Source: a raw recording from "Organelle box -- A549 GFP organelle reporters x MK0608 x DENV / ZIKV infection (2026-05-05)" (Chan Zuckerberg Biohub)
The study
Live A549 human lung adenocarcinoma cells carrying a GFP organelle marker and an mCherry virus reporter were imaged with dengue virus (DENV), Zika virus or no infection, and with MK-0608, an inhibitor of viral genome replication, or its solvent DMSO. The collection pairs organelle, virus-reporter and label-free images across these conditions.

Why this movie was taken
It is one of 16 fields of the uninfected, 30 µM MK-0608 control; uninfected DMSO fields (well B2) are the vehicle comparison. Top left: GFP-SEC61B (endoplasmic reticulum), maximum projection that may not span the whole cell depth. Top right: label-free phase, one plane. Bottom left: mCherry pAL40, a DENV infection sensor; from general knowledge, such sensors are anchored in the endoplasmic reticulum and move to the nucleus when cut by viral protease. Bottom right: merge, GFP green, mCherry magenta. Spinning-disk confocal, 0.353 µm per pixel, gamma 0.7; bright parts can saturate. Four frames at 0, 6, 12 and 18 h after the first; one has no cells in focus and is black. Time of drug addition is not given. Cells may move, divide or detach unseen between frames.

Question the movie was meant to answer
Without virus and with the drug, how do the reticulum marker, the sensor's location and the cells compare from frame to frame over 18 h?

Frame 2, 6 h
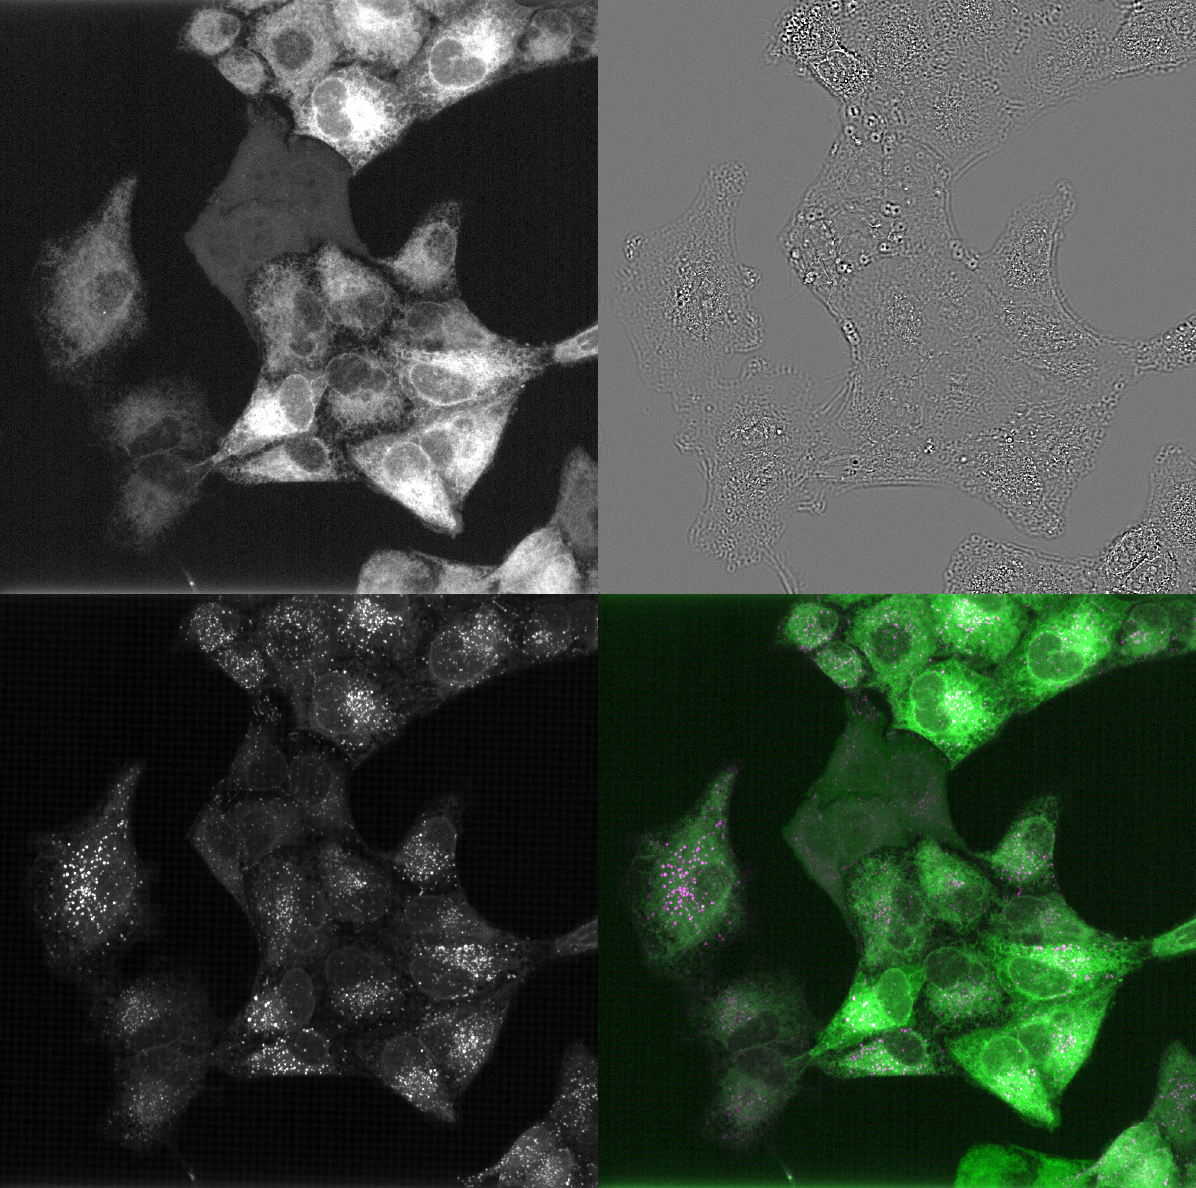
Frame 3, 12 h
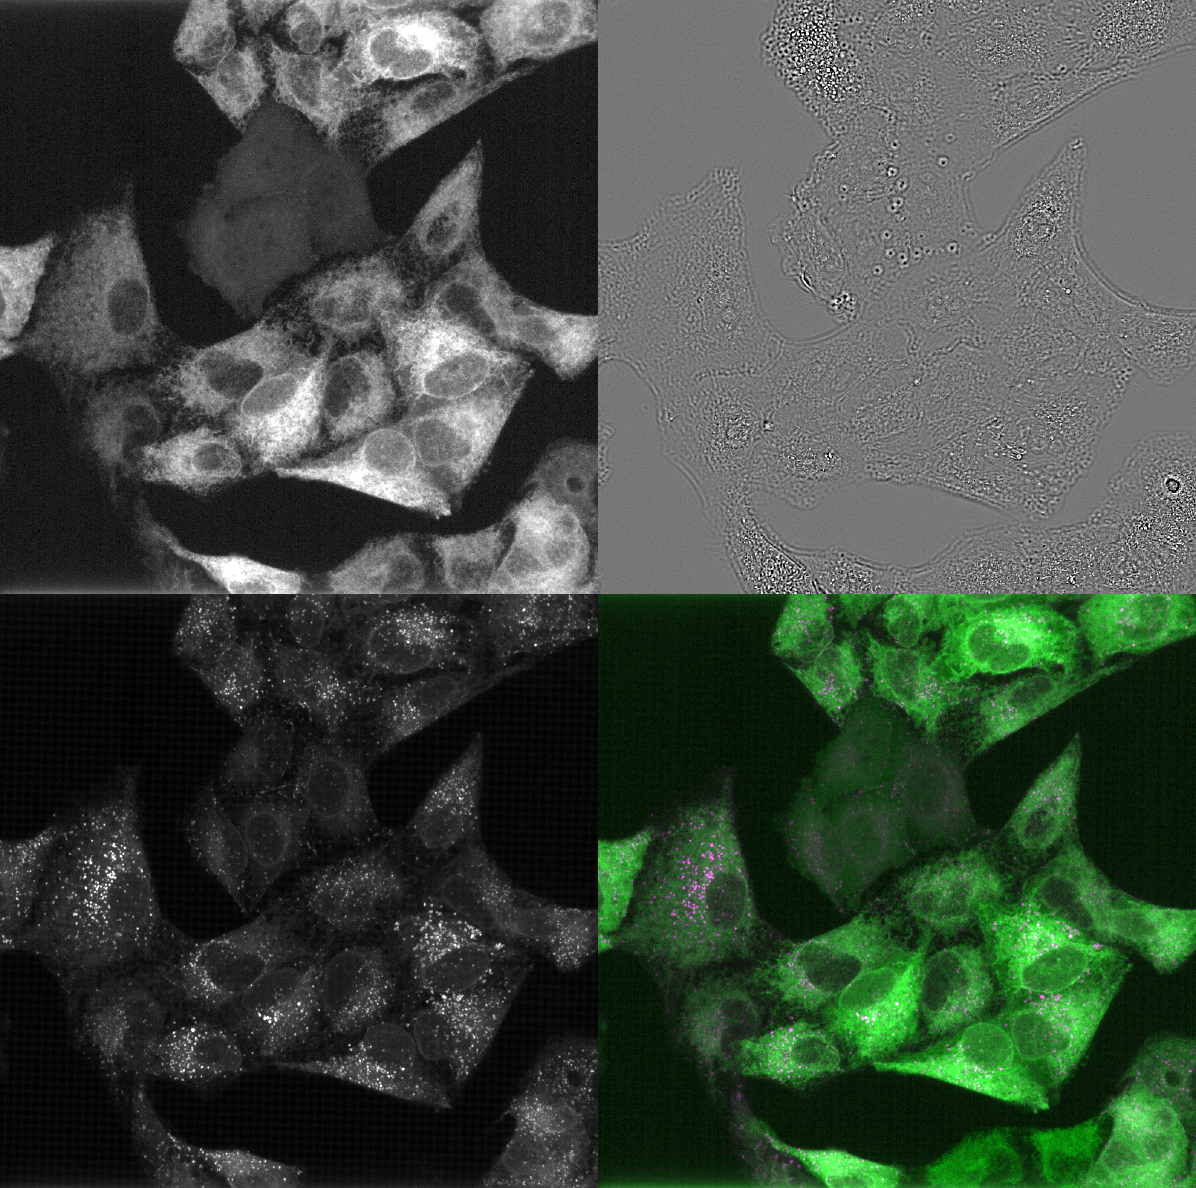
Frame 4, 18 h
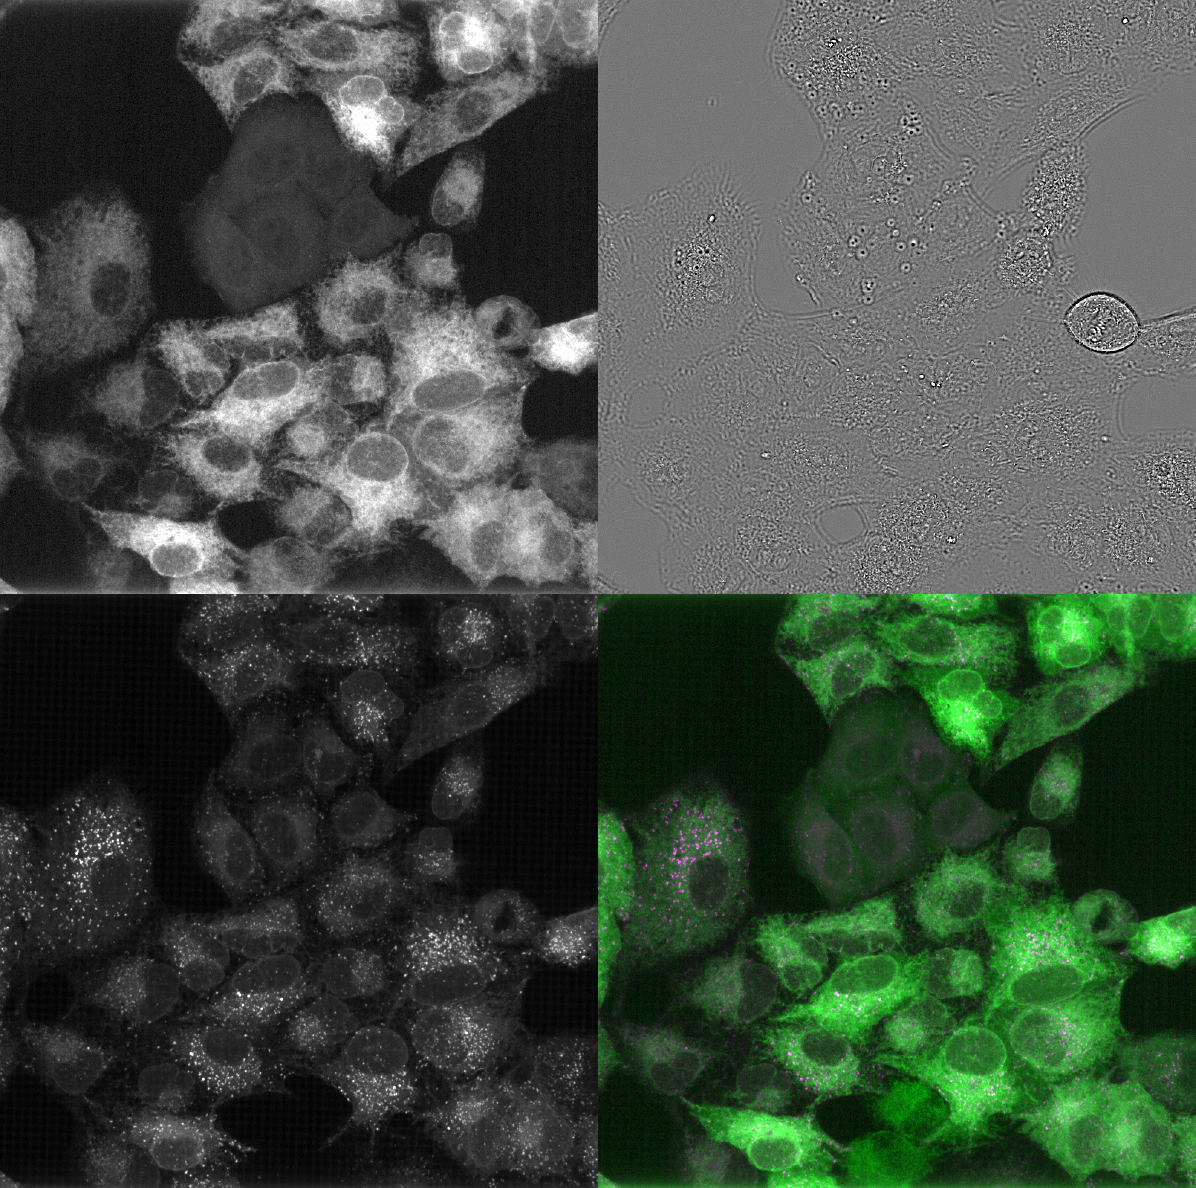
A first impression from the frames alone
Stable island with even, networkless GFP, sensor-rimmed nuclei and unusual phase vesicles. In all three usable frames these cells have low, smooth GFP without a SEC61B network, yet the sensor faintly rims their nuclei, so a nuclear envelope is present. Phase shows ring-like vesicles concentrated over this patch and largely absent from most neighbours, and small dark spots interrupt its GFP. A diffuse signal excluded by vesicles fits cleaved or untethered GFP filling the cytosol and nucleus; autofluorescence in SEC61B-negative cells is the alternative. Low reporter expression, few sensor puncta and many vesicles coincide, so this could be an inherited cell state (for example lamellar-body-like or lipid storage in these type II-like cells) rather than simple marker loss. That link is a guess. A vehicle field is noted to have evenly dim cells, so the drug need not cause dim GFP.

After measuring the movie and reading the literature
Dim cell islands lacking the reticulum GFP pattern
In one patch of four to five cells, GFP is dim and even across cytoplasm and nucleus instead of showing the reticulum network; similar dim smooth cells occur in three of five other fields checked, two of them without drug, and a link to unusual vesicles was not supported.

The cause of this pattern is untested: there is no spectrum, parental control, FRAP, blot or construct description. What follows separates what is seen from what is inferred.

Seen: one patch of four cells, later five, is dim in GFP in 3 of 3 usable frames. Raised gain shows no reticulum network, while neighbours in the same image show network and nuclear rims. The sensor outlines nuclei in the patch, so poor focus alone is unlikely. Nuclear GFP is 0.68-1.01 of cytoplasmic GFP in 13 of 13 measurements, repeated on the same few cells; network-positive cells give 0.19-0.50 in 12 of 12, against a slightly stricter denominator. Absolute nuclear values overlap for 5 of 13. Maximum projection could blur structure and raise nuclear signal, but neighbours in the same projection keep their pattern.

Dim smooth cells occur in 3 of 5 other movies, 2 of 3 vehicle and 1 of 2 drug, so the drug is not required. Their nuclear ratios were not measured.

The vesicle link is not supported. With a clean mask, ring density is higher inside this patch in 3 of 3 frames, but 29%, 21% and 6% of comparable patches match it; elsewhere 7 of 9 island-frames have fewer rings than their surroundings. Strictly defined bodies show no GFP dip beyond random, although a looser set gave a small dip in frame 4. Because one phase plane is compared with a GFP projection, a hole could be hidden. Many dark GFP spots lie inside nuclei and look like nucleoli.

One result partly favours the first reader: the sensor median is lower in this island and in 6 of 9 island-frames elsewhere. Fewer puncta, however, repeat in only 1 of 9, and bleed-through was not tested.

The best fit, about 55%, is a minority of cells with soluble GFP-channel signal and no visible fusion. Autofluorescence of marker-negative cells, about 33%, is a serious rival, supported by similar levels between islands. Clonal growth is inferred from adjacency only.

The nearest paper opened, PMC5085087 (passages), concerns multilamellar bodies in long A549 culture and does not describe this. Reporter silencing and split-tag background are known in kind (PMC4417590, PMC5575300; not opened). What remains is a quality-control note for this dataset: leave such cells out when scoring reticulum shape, and image the parental line with the same settings.

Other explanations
1. Marker-negative cells seen by autofluorescence, about 33%. For: dim, fairly similar level among islands in two wells; overlapping nuclear values. Against: green flavin autofluorescence is usually granular and weaker in the nucleus (general knowledge), but here 13 of 13 ratios are 0.68-1.01. Untested: parental cells, spectrum.
2. SEC61B network too dim, blurred or projected away, about 5%. For: projection and low signal; absolute values fall over time. Against: other dim cells resolve a network, and the sensor resolves nuclear rims in these cells.
3. Inherited vesicle-rich (lamellar-body-like or lipid) state, about 3%. For: ring density is higher inside in 3 of 3 frames of this island; the loose frame-4 GFP dip. Against: 6-29% of patches match it, 7 of 9 other island-frames have fewer rings, strict GFP contrast is within random spread. No lipid or surfactant stain exists.
4. Drug effect, about 2%. Against: dim smooth cells in 2 of 3 vehicle fields.
About 2% other.

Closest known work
Nearest paper opened: PMC5085087 (passages only). Same: A549 can form multilamellar bodies and its authors say the line may be phenotypically heterogeneous. Differs: 25-day culture in Ham's F12, no GFP marker, no marker-negative island. It tests only the vesicle idea and does not explain diffuse GFP. Not opened, seen as search openings: PMC5575300, background of FP1-10-expressing cells in split tags; whether this line uses a split tag is unknown. PMC4417590, silencing of a lentiviral GFP reporter in haematopoietic progenitors; different cells. PMC11988474, A549 stably overexpressing GFP. What is left as new: only that such cells occur in this dataset; no new mechanism is shown.

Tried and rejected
A loose ring detector marked ordinary granular texture (119-166 per island frame), so a stricter one was used; it still counts some granules. The first mask leaked into neighbours at 12 and 18 h and included neighbour edges; the tighter mask reduced the ring excess. Bright-core bodies are slightly fewer inside the island in 3 of 3 frames (6.8 vs 8.0, 4.8 vs 6.3, 5.8 vs 6.6). The smoothness detector under-segments crowded frames and missed one visible smooth cell, so no prevalence is given. Nuclei were placed by hand, without blinding. Gamma was inverted with unknown camera offset and local background subtracted. Bleaching and dilution were not separated as causes of the island's fall in GFP. Frame 1 is black. Searches for free GFP and A549 autofluorescence gave no direct match.

